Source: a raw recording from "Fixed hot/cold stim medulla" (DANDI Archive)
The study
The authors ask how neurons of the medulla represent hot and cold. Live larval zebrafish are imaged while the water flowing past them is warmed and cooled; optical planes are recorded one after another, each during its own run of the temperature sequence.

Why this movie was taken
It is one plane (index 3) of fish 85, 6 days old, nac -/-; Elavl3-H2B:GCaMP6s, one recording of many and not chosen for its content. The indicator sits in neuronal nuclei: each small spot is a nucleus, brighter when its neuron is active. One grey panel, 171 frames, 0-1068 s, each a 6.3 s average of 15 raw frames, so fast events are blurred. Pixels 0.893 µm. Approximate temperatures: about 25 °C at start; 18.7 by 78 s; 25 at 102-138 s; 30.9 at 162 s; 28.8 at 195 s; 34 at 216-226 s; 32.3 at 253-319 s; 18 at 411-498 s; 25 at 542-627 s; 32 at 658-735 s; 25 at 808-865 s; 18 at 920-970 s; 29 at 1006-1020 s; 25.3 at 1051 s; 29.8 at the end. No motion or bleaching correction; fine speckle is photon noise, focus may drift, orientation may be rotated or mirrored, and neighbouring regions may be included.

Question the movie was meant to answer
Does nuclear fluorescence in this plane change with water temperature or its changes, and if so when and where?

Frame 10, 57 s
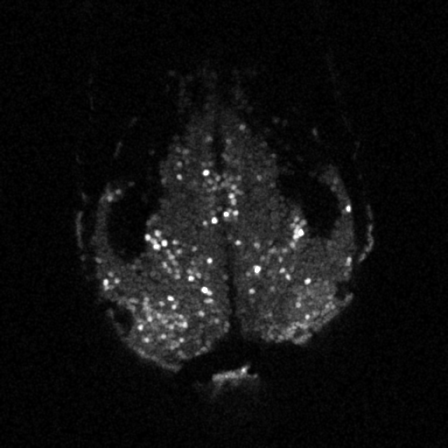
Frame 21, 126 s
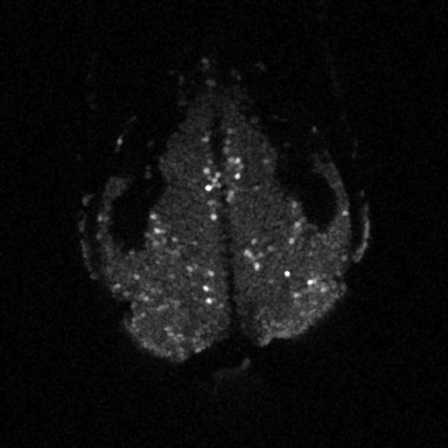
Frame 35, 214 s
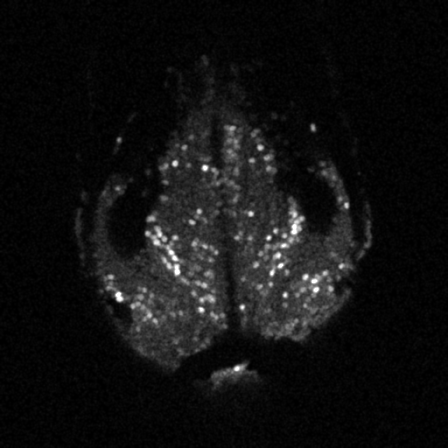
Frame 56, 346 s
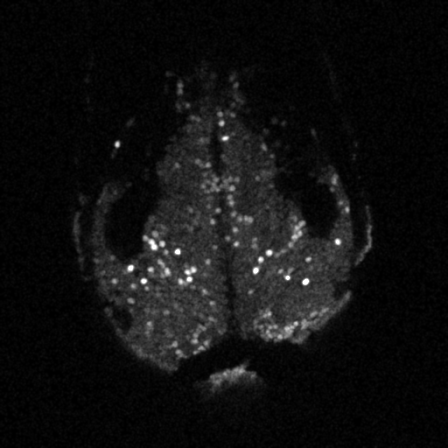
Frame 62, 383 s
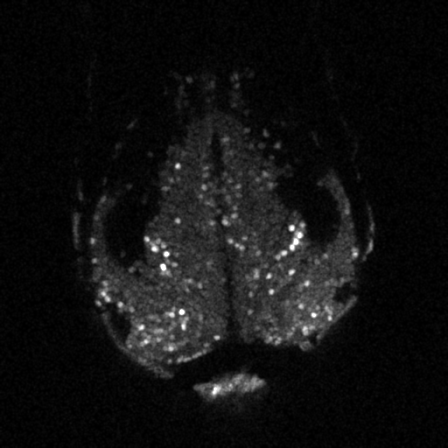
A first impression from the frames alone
Cold recruitment appears at a fixed temperature (about 22 °C), not a fixed delay after cooling begins. Frames and notes: all three coolings to 18-19 °C recruit the same groups, building gradually as the water nears 22 °C. The second cooling had already lasted about a minute from 32 °C before this happened. The third, starting from 25 °C, took only about 20 s. Cooling from 32 to 25 °C recruited few neurons, and a nearly matched depth at about 823-829 s (25 °C) is much sparser. Inference: a low-temperature threshold explains this better than cooling rate or a fixed delay. The partial decline during both 18 °C holds adds an adapting component. Slower calcium clearance in cold could enlarge the response, but many neighbours stay dim.

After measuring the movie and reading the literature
Fish cold neurons lack one fixed switch-on temperature
In the hindbrain of two young zebrafish largely the same neurons light up each time the water is cooled to about 18 °C, but about four in ten of those measured in four further recordings (240 of 622) switched on at water more than 2 °C warmer when cooling began from 32 °C than when it began from 25 °C, so one fixed switch-on temperature does not fit them all.

Limits first. The decisive experiment, varying start temperature and cooling rate separately with a calcium-insensitive marker, cannot be done with these files. Only two fish are usable, the stimulus comes from a caption, and depth is controlled by image matching alone.

The water is cooled to about 18 °C three times, twice from 25 °C and once from 32 °C. The first reader proposed that neurons join at a fixed temperature near 22 °C, not after a fixed delay.

The recruitment is real: 72-81% of responding nuclei are shared between any two coolings in the main plane, about twice chance. It builds gradually and fades in the holds. A fixed delay is excluded, since half-rise comes 29-41 s later when cooling starts from 32 °C in 5 of 5 movies.

The fixed temperature holds only in part. In the main plane 56 of 93 nuclei keep their half-rise temperature within 2 °C; 23 start warmer in the cooling from 32 °C and 14 colder. The median shift is nil, and a threshold with fatigue fits well, though 37 of the 93 reach half-rise at the 18 °C floor, which hides differences. In four other movies 240 of 622 nuclei start more than 2 °C warmer, 51 colder and 331 within 2 °C, and the mean begins at 25.6-27.0 °C instead of 20.7-23.3 °C.

Neither simple alternative suffices. After the same 4 °C drop the siblings respond far more from 25 than from 32 °C, so absolute temperature matters. Yet in a slow cooling, 189 of their 240 early nuclei are brighter at 25-27 °C than at 23-24 °C in the two faster coolings from 25 °C, so momentary rate alone does not decide. Only 86 of the 240 reach a fifth of their amplitude there, so this effect is modest. Low-temperature drive combined with an adapting signal of recent cooling is the best inference; its cellular cause is untested.

Drift follows temperature. Depth-matched frames keep the early response in the siblings (291 of 622 nuclei, against 82 and 88 in the other coolings), but barely in the main plane (29 of 93, against 17 and 15). Frame averaging blurs onset by under 1 °C.

No source paper was found. The nearest result is in mouse lamina I neurons, where cooling responses adapt to baseline and follow end temperature (PMC8374708). This is a zebrafish case of a known kind, and it narrows the first reader's claim.

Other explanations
1. One threshold near 22 °C plus fatigue (first reader). For: main-plane fits and zero median shift there; over half of all nuclei lie within 2 °C. Against: 240 of 622 sibling nuclei. About 12% as a full account.
2. Fixed delay. Against: half-rise 29-41 s later in cooling 2 in 5 of 5 movies, p below 1e-15. For: it predicts sibling cooling 2 better than pure level (0.53-0.79 against 0.09-0.39). About 2%.
3. Pure cooling rate. Against: R2 0.14-0.44 and activity in the holds; slow-cooling result in 189 of 240. About 3% alone; cooling 2 was faster (about 0.15 °C/s), so a rate contribution remains.
4. Drift or focus. For: drift follows temperature; depth-matched frames agree less well (0.88-0.92 in sibling cooling 2) than hold frames do among themselves (0.93-0.96). Against: after matching on pixels outside cold nuclei, 291 of 622 sibling nuclei still exceed 0.2 at 23.8-26.2 °C in cooling 2, against 82 and 88 of 622 in coolings 1 and 3 at a colder 22.8-24.2 °C. In the main plane the mean excess is only 0.06 and 29 of 93 exceed 0.2, against 17 and 15, so drift is not excluded there. About 10%.
5. Temperature-dependent fluorescence or slower calcium clearance. Nuclei chosen as non-responding are not brighter at 18 than at 32 °C, but that choice weakens the test. About 3% as the cause; may enlarge responses.

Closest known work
Nearest: PMC8374708 (opened), mouse lamina I projection neurons imaged in vivo. Same: cooling ramps from different baselines; responses adapt to baseline and decline in stable cold, while end temperature sets response size. It cites Ran et al. (not opened) as finding spinal cold responses sensitive to change rather than absolute temperature. Differs: mouse spinal cord, 0.2-2.5 °C/s. Left as new: the joint dependence in zebrafish hindbrain nuclei at about 0.1 °C/s, and per-nucleus counts.
PMC7025288 (opened; review): peripheral cold receptors that adapt and nociceptors that respond late and long.
PMC10624821 (opened; fly): thermometer and fast-adapting second-order neurons.
PMC13171105 (opened; mouse cold-selective spinal neurons): no history test in the passages read.
PMC10641456 (opened; fly larva): high sensitivity to temperature change.
PMC9831669 (opened, no matching passage).

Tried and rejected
Pure level, pure rate, pure relative cooling and fixed delay. Brightness change with temperature. Drift as main cause in siblings; not excluded in the main plane. The first early-against-slow-cooling correlation (0.60-0.82) shared a baseline and divisor; with independent baselines it is 0.41-0.72 in siblings and 0.32 in the main plane, where non-cold nuclei give -0.34, so the main-plane value is unreliable. rec_16127380 dropped. Two guessed paper ids unavailable.
Averaging: each frame covers 6.3 s, at most about 0.95 °C of cooling at 0.15 °C/s (0.7-0.8 °C in coolings 1 and 3), and the traces were smoothed over 3 frames. This blurs onset, and slightly more in cooling 2, but cannot by itself make the 2.4-5.2 °C sibling gap between cooling 2 and the other coolings. It is a single plane, not a projection. Display gamma was inverted; saturation was not recoverable.

